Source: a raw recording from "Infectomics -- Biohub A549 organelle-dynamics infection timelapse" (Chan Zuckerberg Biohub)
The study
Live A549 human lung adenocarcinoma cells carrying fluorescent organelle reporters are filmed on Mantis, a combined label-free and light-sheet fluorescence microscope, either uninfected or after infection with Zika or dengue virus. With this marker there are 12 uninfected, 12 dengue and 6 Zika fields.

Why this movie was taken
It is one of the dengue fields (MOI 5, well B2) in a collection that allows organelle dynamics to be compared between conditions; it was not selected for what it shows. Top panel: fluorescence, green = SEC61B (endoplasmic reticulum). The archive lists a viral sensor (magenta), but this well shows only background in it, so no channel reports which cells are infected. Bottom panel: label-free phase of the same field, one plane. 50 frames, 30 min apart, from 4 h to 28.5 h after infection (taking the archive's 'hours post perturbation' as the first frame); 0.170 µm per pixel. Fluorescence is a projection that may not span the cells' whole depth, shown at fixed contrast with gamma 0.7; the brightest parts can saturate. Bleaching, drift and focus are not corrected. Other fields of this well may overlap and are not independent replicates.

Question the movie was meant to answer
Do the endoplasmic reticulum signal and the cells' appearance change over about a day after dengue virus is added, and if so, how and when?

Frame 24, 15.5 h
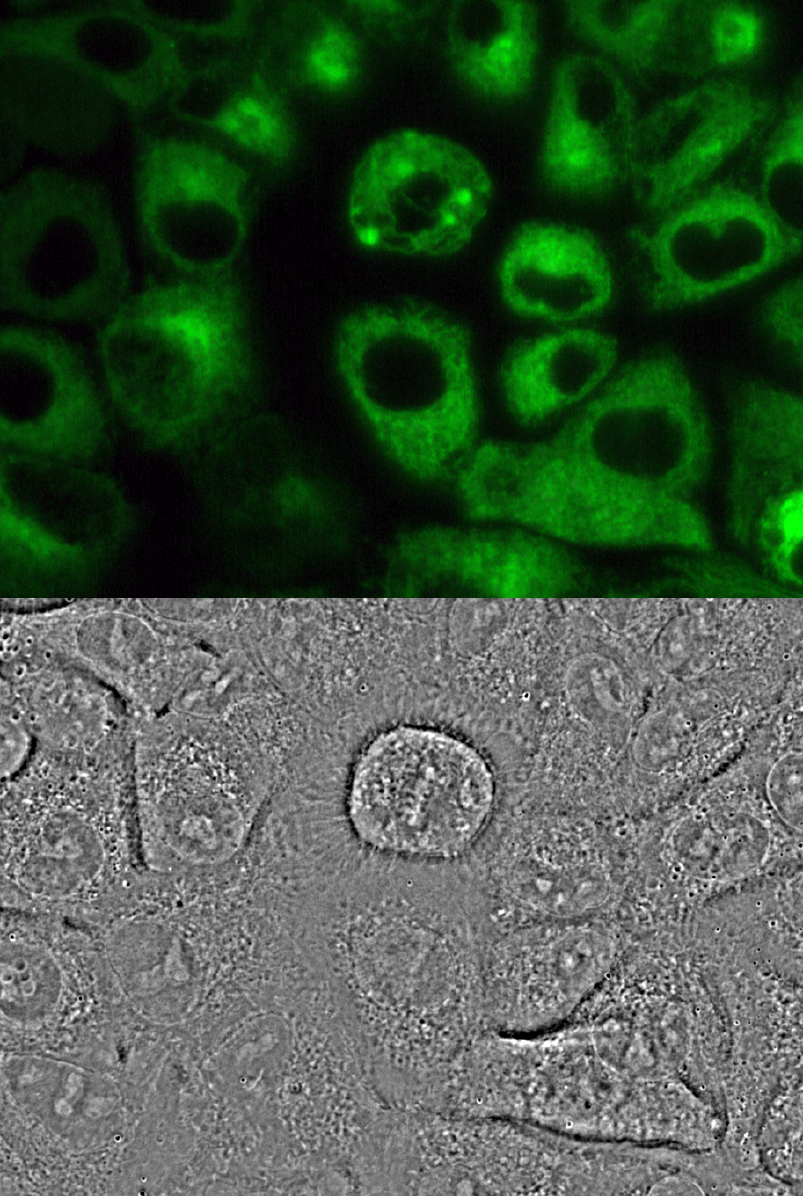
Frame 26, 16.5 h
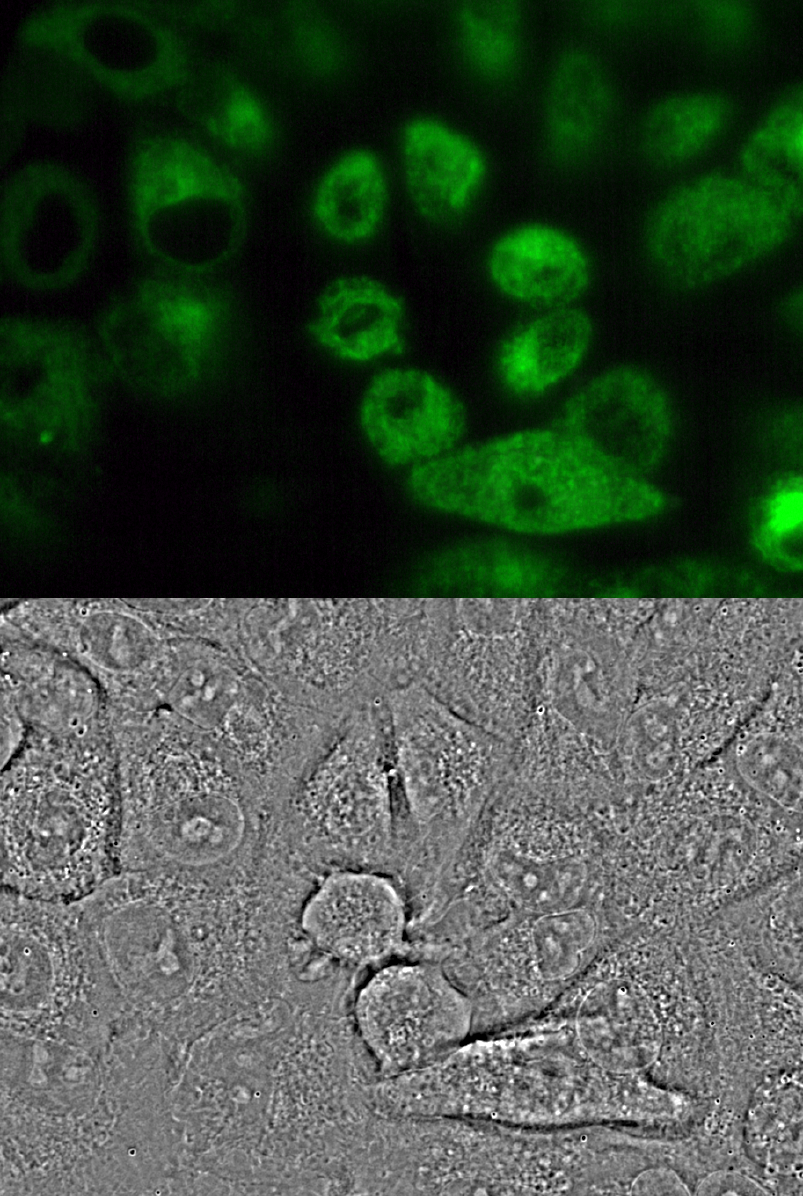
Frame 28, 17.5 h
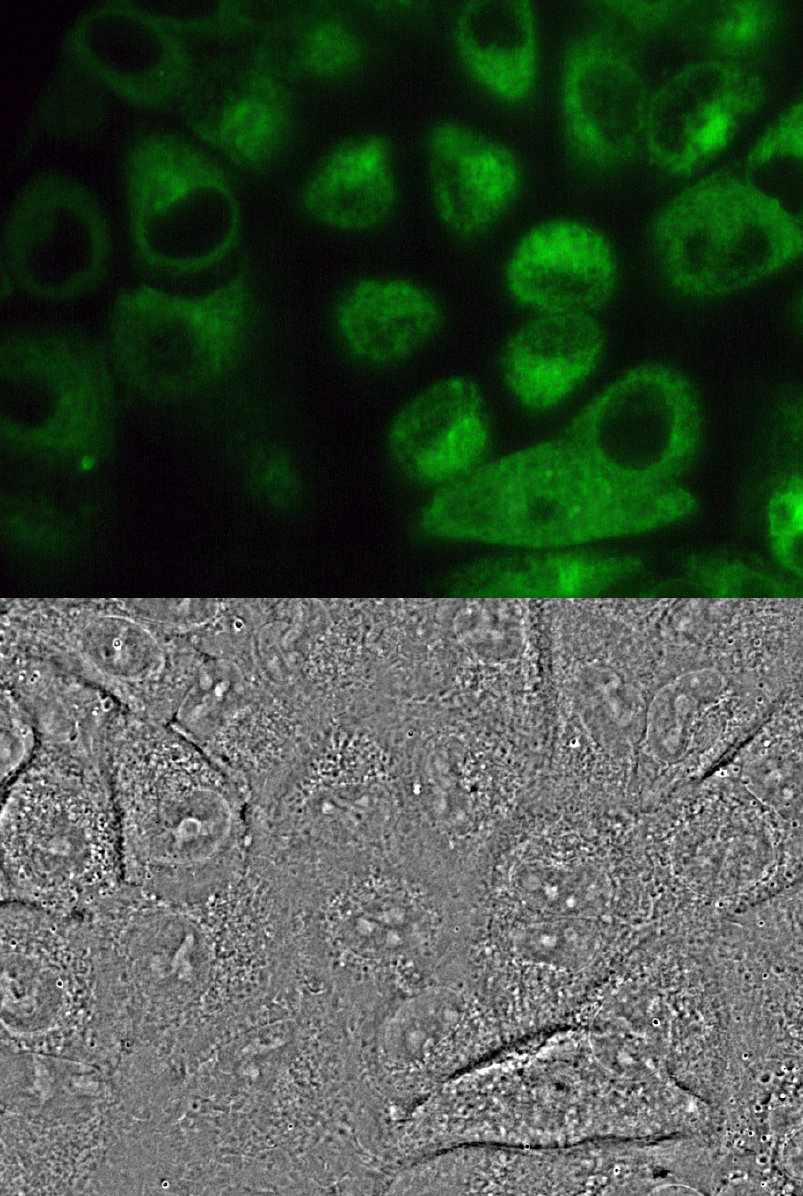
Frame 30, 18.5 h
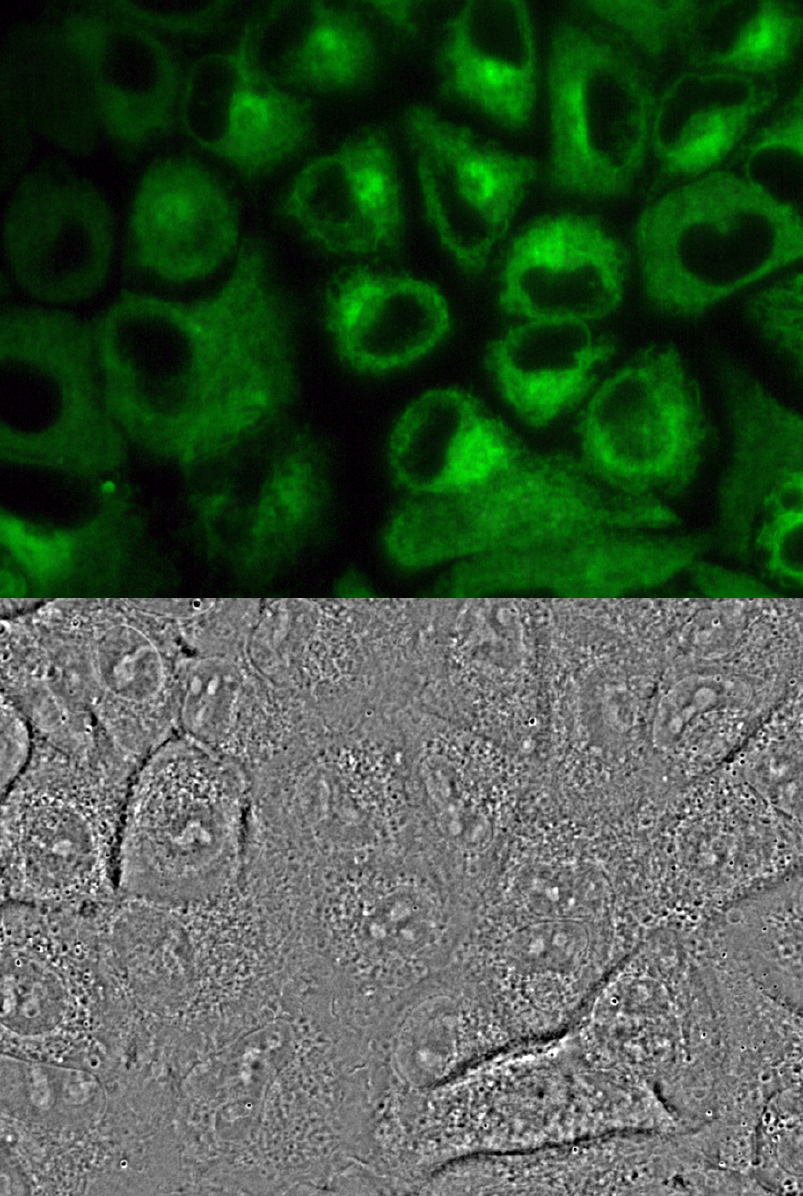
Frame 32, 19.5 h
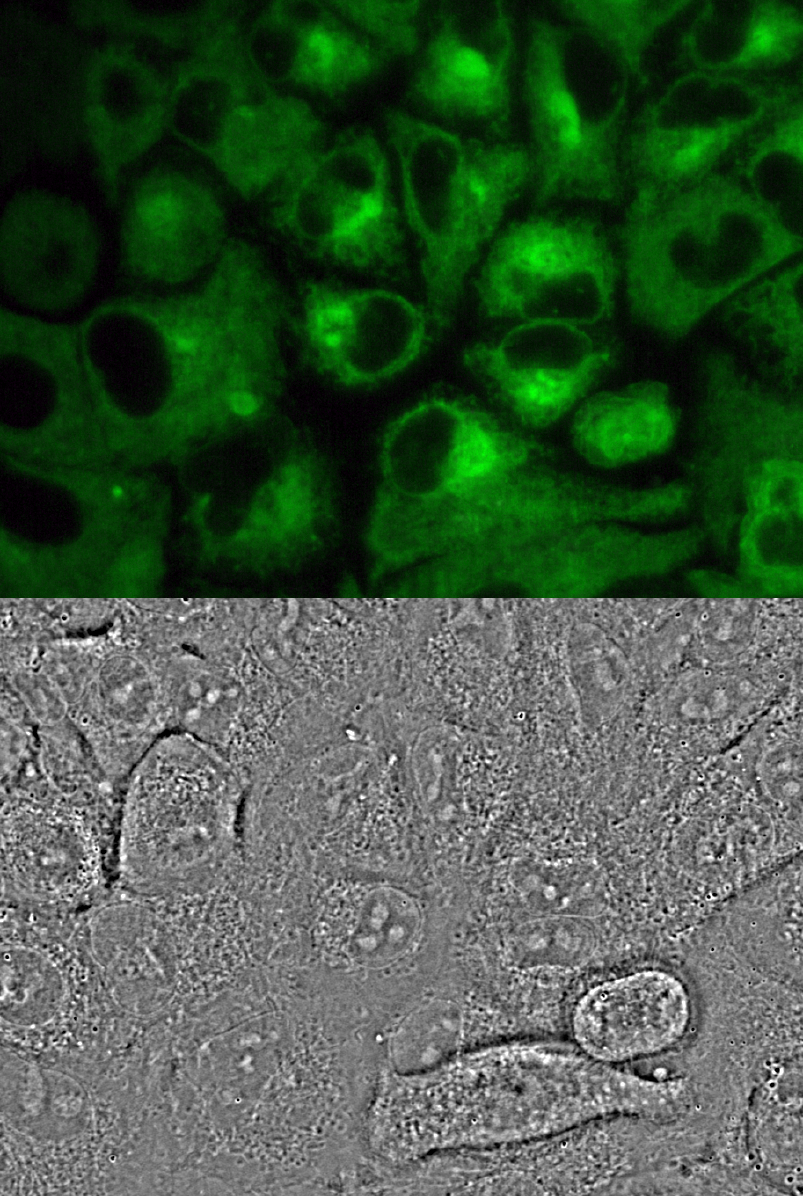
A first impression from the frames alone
Cells that die early carry evenly spread ER hours beforehand, while neighbours that survive hold compact juxtanuclear ER. Seen: at 18.5-20.5 h, when sampling is favourable, SEC61B fills three cells rather evenly with little dense juxtanuclear mass. These are the spindle-shaped cell, the large flat left-hand cell and the notched-nucleus cell. All three bleb by 22.5-23.5 h. In the same frames the central daughters hold bright compact ER beside the nucleus, and they persist. The flat left-hand cell had a denser patch beside its nucleus at about 13-15.5 h, so its ER seems to have spread before death. Inference: a cell-specific loss of ER polarity, from stress, infection or flattening, may precede death by several hours. The notes looked only for a sheet-wide ER change and could miss this. The spindle-shaped cell was even from 4 h, so in that cell the pattern is not a late change. Local sampling height and cell thickness are real alternatives.

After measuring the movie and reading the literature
Even ER does not clearly foretell cell death
In dengue-treated lung cells, 10 of 27 cells with evenly spread endoplasmic reticulum (ER) later died against 7 of 34 with bunched-up ER, a difference small enough to be chance, and all nine untreated cells measured had even ER and lived.

The claim needs even ER to precede death more often than compact ER, in other fields, at full depth and in infected cells. Full depth and infection cannot be tested here. The first part came out weak: 10 of 27 even cells and 7 of 34 more compact cells died (p=0.25), with the direction reversed in one of five dengue fields.

The scene itself is real. Spindle, left and notched cells bleb at frames 38, 39 and 40, and at frames 31-33 they are more even (1.38-1.72) than five of six central daughters (1.96-2.62). A compact daughter in the same movie also died, at frame 42. Used as a continuous score over 61 cells, evenness is nominally linked to death (AUC 0.32, p=0.033; within fields p=0.028). That counts against dismissing it outright.

The link fades once division is considered. Most central compact cells come from divisions seen during filming. Of 21 cells traced to a division before frame 32, 2 died; of 40 others, 15 did (p=0.034). Among those 40, evenness does not separate fates (AUC 0.36, p=0.15; within fields p=0.30), although 15 deaths leave room for a modest effect. Nine of nine uninfected cells were even, and no blebbing was seen in 32 sampled uninfected frames. Even ER alone is therefore ordinary.

The change over time rests on one cell. The left cell goes from patchy to even between frames 28 and 30 as its nucleus turns from hazy to dark. The projection may not span the cell's depth, and its height shifts through the movie, so it could have produced much of that step. A comparison at similar haze still shows some spreading. The spindle looked even from the start; the notched cell changed little.

Why compact cells are compact is open. Two of two traced uninfected daughters are not compact by this measure (1.40, 1.43), and undivided or untraced dengue cells are somewhat more compact than uninfected ones (1.55 vs 1.40, p=0.003, one uninfected field). That fits published perinuclear ER gain in dengue (PMC9640912) and perinuclear concentration in Zika and dengue (PMC10754076), and would invert the first reader's idea. No infection readout exists in well B2.

Limits: outlines and fates by hand, not blind; some masks include background; sisters and overlapping fields are not independent; many uncorrected tests. What remains is a hint about division history, not a warning sign in the ER.

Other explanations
1) Loss of ER polarity precedes death by hours. About 0.1. For: the left cell spreads about 4.5 h before blebbing; pooled AUC 0.32. Against: clear in 1 of 3 named cells and coincident with a change of sampled height; 17 of 27 even cells lived; 7 compact or intermediate cells died.
2) Compact ER is a dengue-linked state, so the even cells are the less or differently infected ones. About 0.2. For: undivided or untraced dengue cells are more compact than uninfected ones (median 1.55 vs 1.40, p=0.003; 40 vs 9 cells, one uninfected field); 2 of 2 uninfected daughters lack high ratios; published perinuclear ER gain in dengue and Zika (PMC9640912, PMC10754076). Against: no infection readout in B2; in C4 the sensor is nuclear in compact and even cells, including even-looking cells that died, and the sensor was not checked in an uninfected well.
3) Sampling height and cell thickness alone. About 0.1 as sole cause. For: the left cell's change coincides with a height step. Against: even and compact neighbours coexist in one frame.
4) Death falls on non-dividing, perhaps arrested, cells. Compatible with the best explanation; arrest and infection untested.

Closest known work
Nearest, opened in part: PMC9640912, live dengue infection of U2OS cells with an ER reporter. Same: single-cell ER followed over hours; perinuclear ER signal rises with infection. Differs: other cells, 20 h, and the passages read show no link to time of death.
Opened in part: PMC10754076, Zika and dengue gather ER in perinuclear compartments from about 16 h. Same: timing and juxtanuclear ER. Differs: mainly Zika in other reporter cells, no survival comparison in the passages read.
Not opened (abstract excerpts only): PMC7708840, PMC3366941, PMC8310316.
Left as new: only an untested hint that cells dividing after dengue was added rarely die by 28.5 h (2 of 21). No paper using ER evenness to predict death was found in four literature searches and one dataset search; that is a narrow search.

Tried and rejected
Not run, though needed for the claim: full-depth stacks (not supplied), infection staining (none), blind outlining and fate scoring, and measurement in further dengue and uninfected fields.
Seeded watershed on three B2 fields gave the same direction (AUC 0.31, p=0.054; cv p=0.043) but leaked between cells and was replaced by hand outlines. Those include some background: one C4 value is 72, and several ratios vary widely between frames.
Division labels of three cells were corrected after re-inspection: two C4_002001 cells were daughters, and one B2_001001 cell divided only after frame 32. My earlier claim that size explains the result was dropped: area separates all cells (AUC 0.67, p=0.04; within fields p=0.005) but not strictly undivided ones (AUC 0.52).
Mean brightness did not separate fates (p=0.20). Rounded pairs in the uninfected field proved to be divisions.

